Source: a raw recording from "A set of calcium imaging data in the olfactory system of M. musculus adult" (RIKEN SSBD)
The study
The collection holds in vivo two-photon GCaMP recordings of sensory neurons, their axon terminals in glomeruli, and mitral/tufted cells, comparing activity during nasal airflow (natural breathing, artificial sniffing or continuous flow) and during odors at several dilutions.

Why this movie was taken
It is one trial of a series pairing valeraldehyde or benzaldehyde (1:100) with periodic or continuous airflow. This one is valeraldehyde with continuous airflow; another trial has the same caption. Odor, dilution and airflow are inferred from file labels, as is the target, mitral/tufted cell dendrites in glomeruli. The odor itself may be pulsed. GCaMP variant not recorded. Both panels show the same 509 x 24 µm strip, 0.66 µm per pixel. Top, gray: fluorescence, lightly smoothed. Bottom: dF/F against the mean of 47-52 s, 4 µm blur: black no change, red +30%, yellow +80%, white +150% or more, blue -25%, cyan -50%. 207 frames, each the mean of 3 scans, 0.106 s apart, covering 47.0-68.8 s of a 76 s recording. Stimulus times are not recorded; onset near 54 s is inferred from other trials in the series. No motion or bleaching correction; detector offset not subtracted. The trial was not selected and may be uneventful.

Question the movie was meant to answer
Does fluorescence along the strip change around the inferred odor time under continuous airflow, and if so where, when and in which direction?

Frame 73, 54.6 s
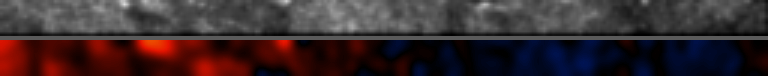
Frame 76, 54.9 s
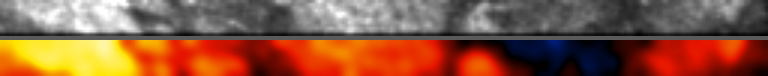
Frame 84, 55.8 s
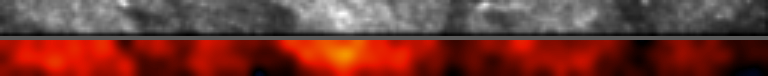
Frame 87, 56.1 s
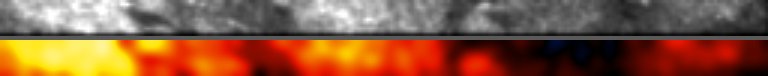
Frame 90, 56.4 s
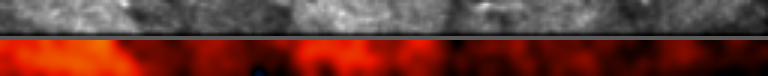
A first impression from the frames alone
One putative glomerulus runs about half a cycle behind the strongest one and outlasts it. The patch is at or below baseline when the end patch peaks (54.9, 56.1, 57.3, 57.8, 59.7 s) and raised when the end patch is in its trough (55.8, 56.9, 57.6, 58.7, 60.0, 60.7 s). It is still raised at 61.3 and 61.9 s, after the end patch has collapsed. A lag near half a period cannot by itself separate delayed excitation from inhibition during each pulse followed by release. The tail after the last pulse is the informative part: slow or late drive predicts it, and so does prolonged rebound. In other work, mitral and tufted cells are known to respond at different phases of the sniff cycle, but here air was continuous and only the odor probably cycled, so the phase may come from odor kinetics and local circuit rather than airflow.

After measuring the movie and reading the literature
One bulb patch brightens between odor pulses
In a mouse olfactory bulb under steady nasal airflow, one patch, probably a glomerulus, was brighter 0.3 s after the peak of the strongest patch than at that peak in 20 of 20 valeraldehyde pulses over two trials, and stayed bright for about 1 s or more after the last pulse; why is untested.

No blank, single pulse, changed interval or inhibitory recording is available, and my test for repeated suppression came out weak. The timing is therefore seen; its cause is untested.

Under steady airflow, valeraldehyde drives this strip of olfactory bulb about every 0.6 s. Most patches follow with small to moderate lags. One, probably a glomerulus, does the reverse: it is brighter 0.32 s after the strongest patch's peak than at that peak in 10 of 10 pulses here and 10 of 10 in the repeat trial. Its rhythm is 15.5% dF/F at 157 degrees, and 14.7% at 170 degrees in the repeat, well above odor-free windows. The phase is uniform inside the patch and jumps at its edges; registration does not change it. Frame averaging limits timing to about 0.1 s but cannot invert a response.

The patch also stays raised for about 1 to 1.5 s after the last pulse in both trials. The middle patch has a tail too, clearest in this movie, so persistence is not unique.

The first reader rightly said that a half-cycle lag cannot separate delay from inhibition, and the pre-odor airflow rhythm is indeed almost absent. The tail is not decisive, since slow drive and rebound both predict it. Averaged over both trials, the patch dips by about 15% before its first rise, suggesting early suppression. But the dip also occurs with benzaldehyde, it exceeds its null only when trials are pooled, and the patch goes below baseline in just 5 of 20 pulses. A kernel allowed to go negative has almost no advantage once the first pulse is left out. Late excitation is likely; repeated suppression on top of it is about an even bet against simple delay. A valve transient is not excluded.

The antiphase depends on condition. It is absent with benzaldehyde (3, 2 and 0 of 10 pulses) and unclear with periodic air (6 of 10). In the repeat trial the end patch is modulated less than half as strongly while this patch is unchanged, arguing against optical spill and against suppression scaling with that neighbour. All of this is one field of view.

The probable source paper, on mechanosensory phase coding, could not be read; the file label suggests its Figure 8 or S8 uses these trials. The nearest paper opened reports glomerulus- and odor-specific slow, suppressed and biphasic input; phasic suppression and inhibition-dependent coupling to odor pulses are also known. What is left is one clean, repeatable example in steady air.

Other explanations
(1) Purely delayed, slow excitation, about 40%. For: P crosses 20% later than E, S and T (149: 55.68 vs 54.73-54.83 s; 148: 55.04 vs 54.51-54.73 s); long tail; positive-only kernel adequate without the first pulse; troughs below baseline in only 5 of 20 pulses; after the last pulse P falls from 34 to 8% within 0.4 s with no new pulse. Against: first-pulse dip. (2) Pure inhibition plus rebound, about 5%. For: first-pulse dip, rise between pulses. Against: troughs above baseline, peaks to 40-45%, plateau near +50% in 150. (3) Flow or pressure transients from odor-valve switching, about 7%, not excluded without a blank. For: onset dip also in T and in both benzaldehyde/continuous trials. Against: no antiphase in P for benzaldehyde (6.7-9.7% at 27-35 deg). (4) Motion, focus or optical spill, about 3%. Against: registration result, patch-shaped phase; spill of E or S would be in phase; in 148 E modulation is less than half (34 vs 75%) while P is unchanged (14.7 vs 15.5%), which also argues against suppression scaling with E.

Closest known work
Nearest, PMC8059884 (opened by passages): glomerulus- and odor-specific timing of glutamate input, with slow, outlasting, suppressed (7.2%) and biphasic (3.5%) responses; its abstract says suppressed calcium nearly always goes with suppressed glutamate. Same: delayed, prolonged and biphasic glomerular responses; differs: inhalation-driven. What is left as new is only the setting: antiphase to an odor pulse train in steady air, in one patch, two trials. PMC6597857 (opened by passages): phasic inhalation-linked suppression in 9% of mitral and 2% of superficial tufted cell-odor pairs, and suppression by clean air alone; differs: cells and inhalations. PMC9145232 (opened by passages): mitral/tufted coupling to 2 and 20 Hz odor pulses with constant flow and blanks, altered by GABA-A clamp; differs: electrophysiology, no antiphase glomerulus in passages read. PMC8127944 (opened by passages): glomerular responses to plumes; cites rebound after inhibition in tufted cells. PMC3610170 (opened by passages): sniff-linked glomerular dynamics, nothing equivalent in passages read. PMC7485133 (opened by passages): review, tufted cells early and mitral cells late.

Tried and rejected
Motion as cause: registration left phase and amplitude unchanged in 149; 144 and 145 do shift during odor (144 by up to 2 px on average) and match the main field less well (0.48-0.62), so their weak P phases are uncertain; shifting regions to match changed little. Kernel evidence for repeated suppression: does not survive leaving out the first pulse. Fast in-train fall as proof of suppression: falls 54-107% versus 14% (149) and 37% (148) after the last pulse, but a second post-train peak in 149 falls 77%. Dip in 149 alone: -12.5% is within its pre-odor minimum of -13.3%; only the pooled dip exceeds its null, and it is not odor-specific (benzaldehyde aligned mean -15% in P). Subtracting the airflow rhythm in 150 exposes a P odor component of 21.3% at 102 deg, but assumes linear addition. Fixed latency versus fixed phase: not separable, every train has the same period.

